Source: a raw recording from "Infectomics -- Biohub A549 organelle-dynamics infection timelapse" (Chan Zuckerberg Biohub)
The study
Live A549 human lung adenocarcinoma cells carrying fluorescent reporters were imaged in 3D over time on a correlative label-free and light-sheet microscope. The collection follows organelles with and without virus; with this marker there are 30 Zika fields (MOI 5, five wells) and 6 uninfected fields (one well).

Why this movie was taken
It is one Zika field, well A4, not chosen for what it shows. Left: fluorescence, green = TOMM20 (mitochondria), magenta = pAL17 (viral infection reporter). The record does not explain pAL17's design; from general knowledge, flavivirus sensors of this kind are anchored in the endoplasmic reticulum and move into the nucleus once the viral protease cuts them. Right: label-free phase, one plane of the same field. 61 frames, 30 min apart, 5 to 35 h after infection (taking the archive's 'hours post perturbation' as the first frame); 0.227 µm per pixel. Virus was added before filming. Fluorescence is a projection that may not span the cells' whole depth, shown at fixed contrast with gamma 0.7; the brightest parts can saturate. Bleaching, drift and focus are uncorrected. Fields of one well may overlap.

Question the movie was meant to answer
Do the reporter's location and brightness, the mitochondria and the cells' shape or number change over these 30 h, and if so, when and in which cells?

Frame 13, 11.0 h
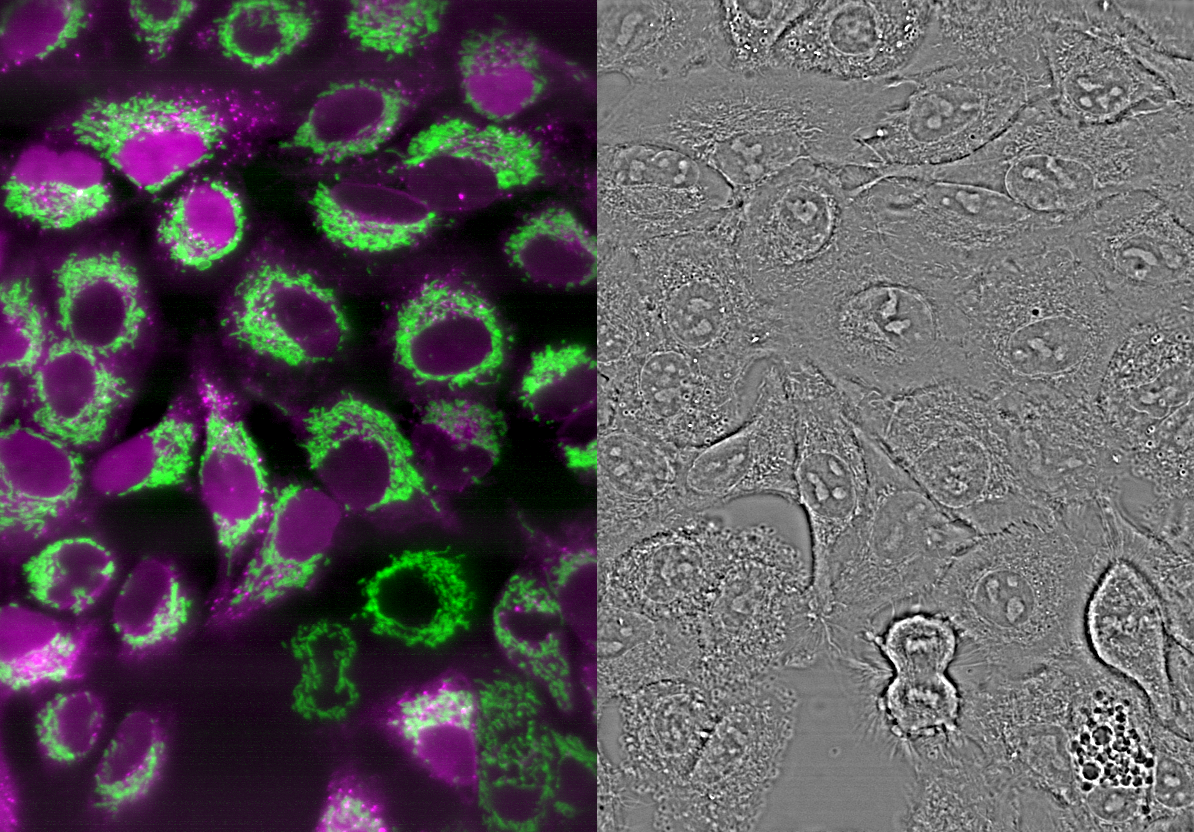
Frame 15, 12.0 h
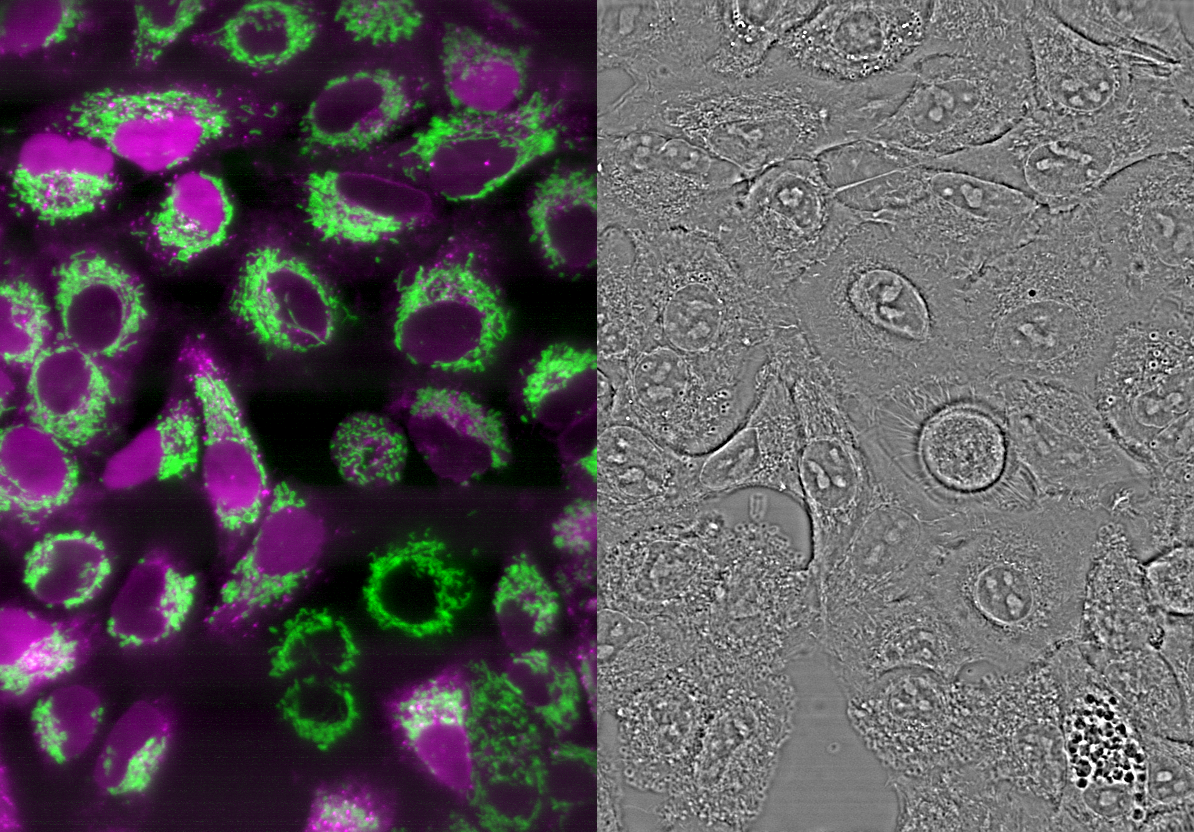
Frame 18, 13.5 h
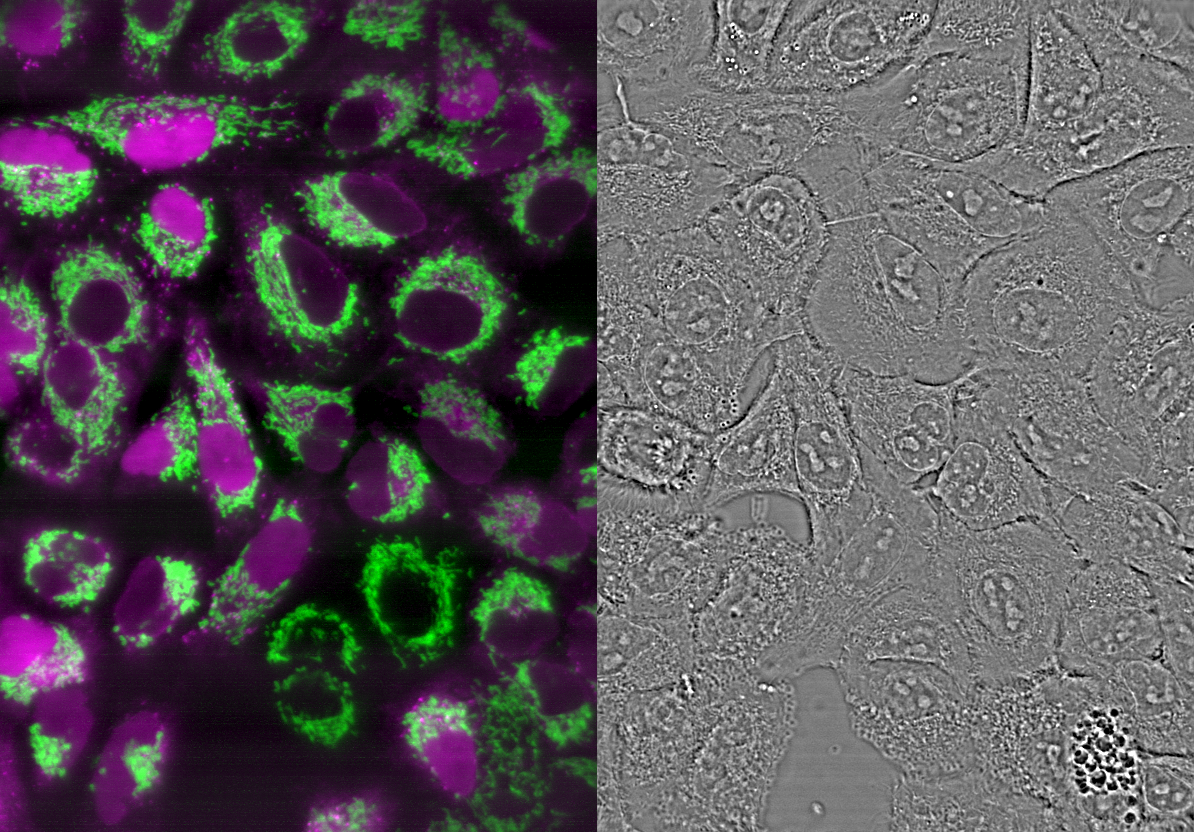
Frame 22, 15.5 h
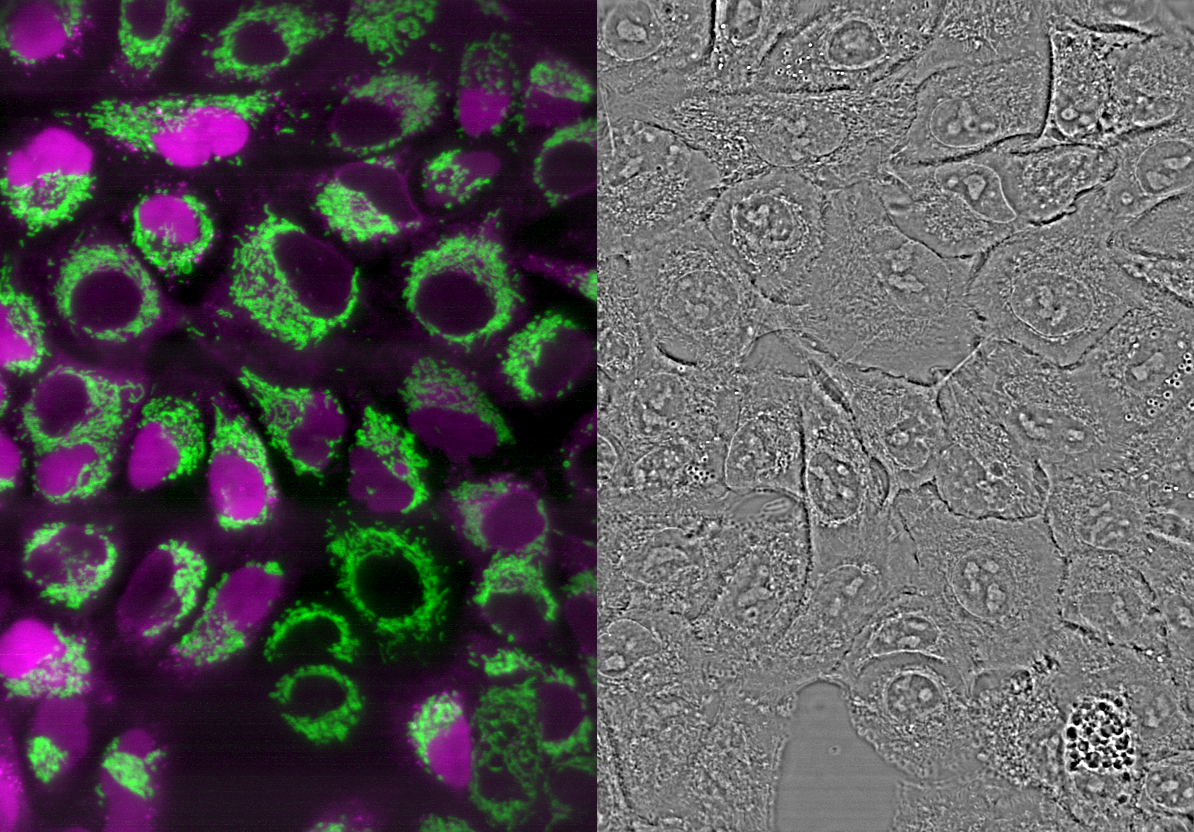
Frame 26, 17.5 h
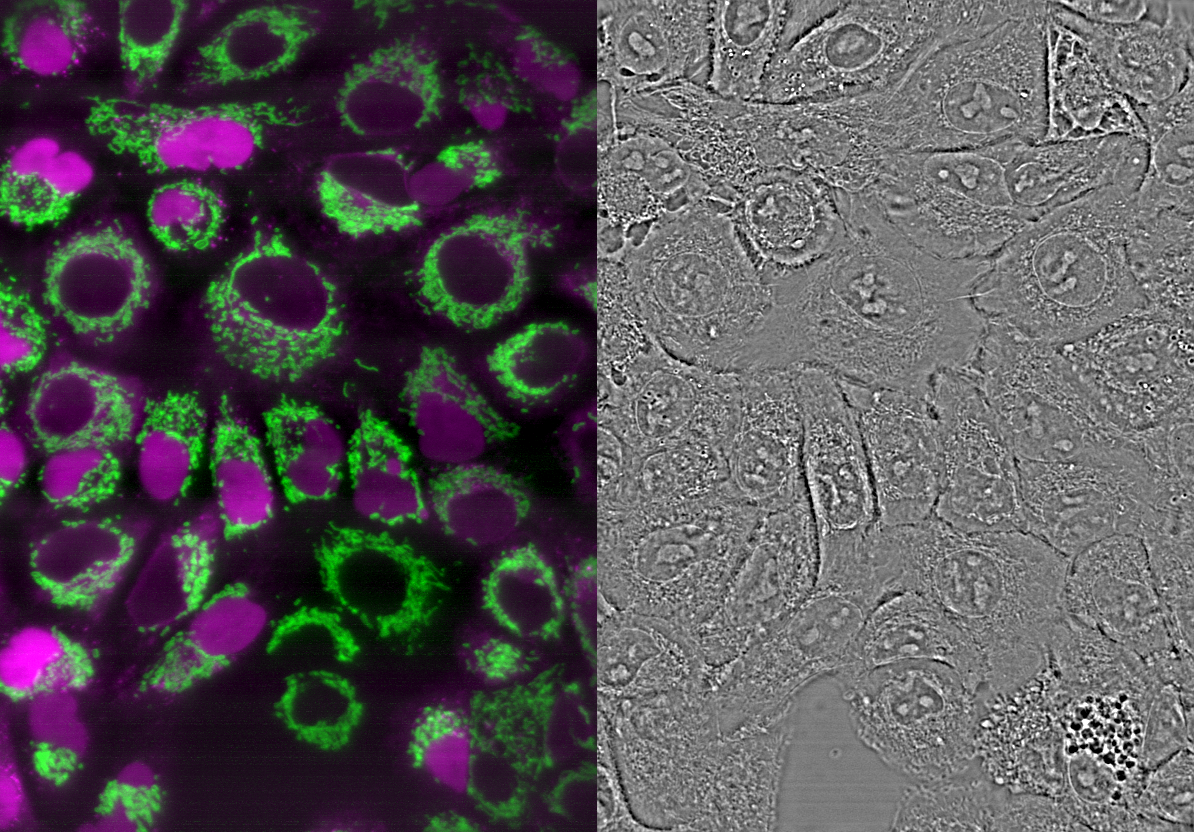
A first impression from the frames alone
No cell with a strongly bright nucleus is seen to divide afterwards, raising both arrest and time-since-mitosis explanations. Seen: the recorded divisions involve cells with weak, moderate or at most fairly bright nuclear pAL17. The strongest nuclei persist for about 12-25 h without mitosis. Known: nuclear contents mix with cytoplasm when the envelope opens. Inference: protease-active cells may arrest. Alternatively, mitosis resets nuclear reporter, so long-interphase cells accumulate more of it. The lack of similar bright nuclei in the uninfected fields argues against the second as the full explanation.

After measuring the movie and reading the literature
One cell with bright sensor nucleus apparently divided
In this Zika field none of seven cells with a bright infection-sensor nucleus was seen to divide, too few to show that they had stopped dividing, and in another well one cell whose sensor was about three times brighter in the nucleus than in the cytoplasm apparently did divide.

The decisive tests were not run: no lineages were tracked, no uninfected division rate was measured and bright cells in other Zika fields were not counted. Whether infected cells slow their division stays open.

pAL17 is presumed, from general knowledge, to stay in the endoplasmic reticulum until viral protease frees it to enter the nucleus. The first reader saw that the brightest nuclei do not divide. In this field 0 of 7 such cells divided in 109 cell-hours with at least twice as much sensor in the nucleus as in the cytoplasm. Three of the 7 died or burst, one left the field, one survived to the end and two faded unresolved. Death therefore competes with division.

That is weak evidence of arrest. From 11-13 divisions counted by eye and a guessed 35 cells, 1.1-1.35 divisions would be expected, and zero would occur about 3 times in 10. With a 24-hour cycle zero would be unlikely (about 1%), and no division was seen in this field after frame 39. The cells were also chosen for brightness.

Of 5 mothers measured, 4 were at or below about 1.1 and 1, in B4, reached 3.3. That cell rounded at frames 25-27 and was two abutting round bodies at 28. Both were near 1.5, then near 3 some 3-5 hours later. Against this, the upper body's signal did not halve as the second appeared, so a neighbour moving in keeps about 15%. If it is a division, strong nuclear signal is not an absolute block; one event says nothing about rate. Its absolute brightness was below that of the brightest nuclei here.

The event also bears on time since mitosis. Division lowered the ratio, but for hours only. In two uninfected fields of one well the median stayed at 0.63-0.83; a few early detections in one field reached 1.39, unchecked, and none reached 2. Long interphase is a poor main explanation, though the uninfected sample is small.

Could the data handling produce this? A projection adds signal from above and below the nucleus, which could lift modest ratios but hardly ratios of 3. Rounded cells lose projected signal, which blurs the B4 bookkeeping. Clipping makes one cell's ratio a lower bound. Bleaching dims nucleus and cytoplasm alike. Frames 30 minutes apart and one phase plane could hide a brief or edge-of-field division.

The nearest paper opened, PMC5850402, used the same kind of sensor in A549 cells and measured death after translocation. What is left as new is one apparent division of a sensor-positive cell. PMC5180086 had already filmed mitoses in Zika-infected neural progenitor cultures.

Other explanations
1. Arrest or slowing in protease-positive cells. For: 0 of 7 divided; 4 of 5 measured mothers were at N/C about 1 or below; P(0) about 0.01 at a 24 h cycle. Against: the apparent B4 division; P(0) 0.26-0.32 at the field's own roughly counted rate; death competes. Partial slowing about 40% likely, and able to coexist with the main account; a complete block about 10-15%, since it survives if the B4 event is not a division.

2. Mitosis resets the nuclear reporter, so bright nuclei are long-interphase cells. For: the B4 ratio falls from about 3 to 1.5 at division; B3 daughters are at 1.0. Against: B4 daughters are back at about 3 in 3-5 h; in 2 divisions (main frame 34, B4 frames 50-51) mothers at or below about 1.1 gave daughters that look nuclear within hours (by eye); in 1 uninfected binucleate cell the nuclei stayed dark in all sampled frames with no division seen (by eye). Two uninfected fields cannot exclude a contribution. About 5% as the main cause.

3. The second B4 body is a neighbour moving in. For: the upper body's red did not halve and the lower box rose at frame 28; cells lie at the left edge. Against: an empty site half an hour earlier, abutting round shapes in phase, near-equal red at 29 and parallel N/C recovery. About 15%.

4. Display or projection artefact: see full report. Under 5% for the strongest nuclei.

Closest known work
PMC5850402 (opened, passages) is nearest: A549 cells with an ER-tethered NLS-GFP Zika protease reporter. Same: nuclear translocation from 8-9.5 h in single cells, none in mock, more than half of translocated cells dead within 16 h. Different: the passages read measure time to death, not division, and say the tool could be used to study mitosis. Left as new: one apparent division of a sensor-positive A549 cell and the fall and recovery of its nuclear signal. PMC5180086 (opened, passages): Zika-infected neural progenitors filmed through abnormal mitoses; other cell type, no protease reporter in the passages read. It already shows that cells in Zika-infected cultures divide. PMC9640912 and PMC7354628 (not opened): a dengue protease-dependent live reporter, and nucleoporin cleavage by the flavivirus protease.

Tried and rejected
Automatic bright-blob tracking (reprinted in part) fragmented tracks and took whole cells as nuclei, so its N/C values were dropped. The phase-edge overlay was too noisy. Picture sheets of uninfected fields and close crops of the B4, B3 and main divisions could not be shown (picture limit). The B4 division therefore rests on the small sheet of a check and pixel grids. The last script stopped with an error at the B3 mother and never reached the uninfected binucleate cell; those rest on checks and on the pictures of a check. The darkening of the B3 nucleus at frame 16 is read as envelope breakdown, but overlapping cells make that uncertain.

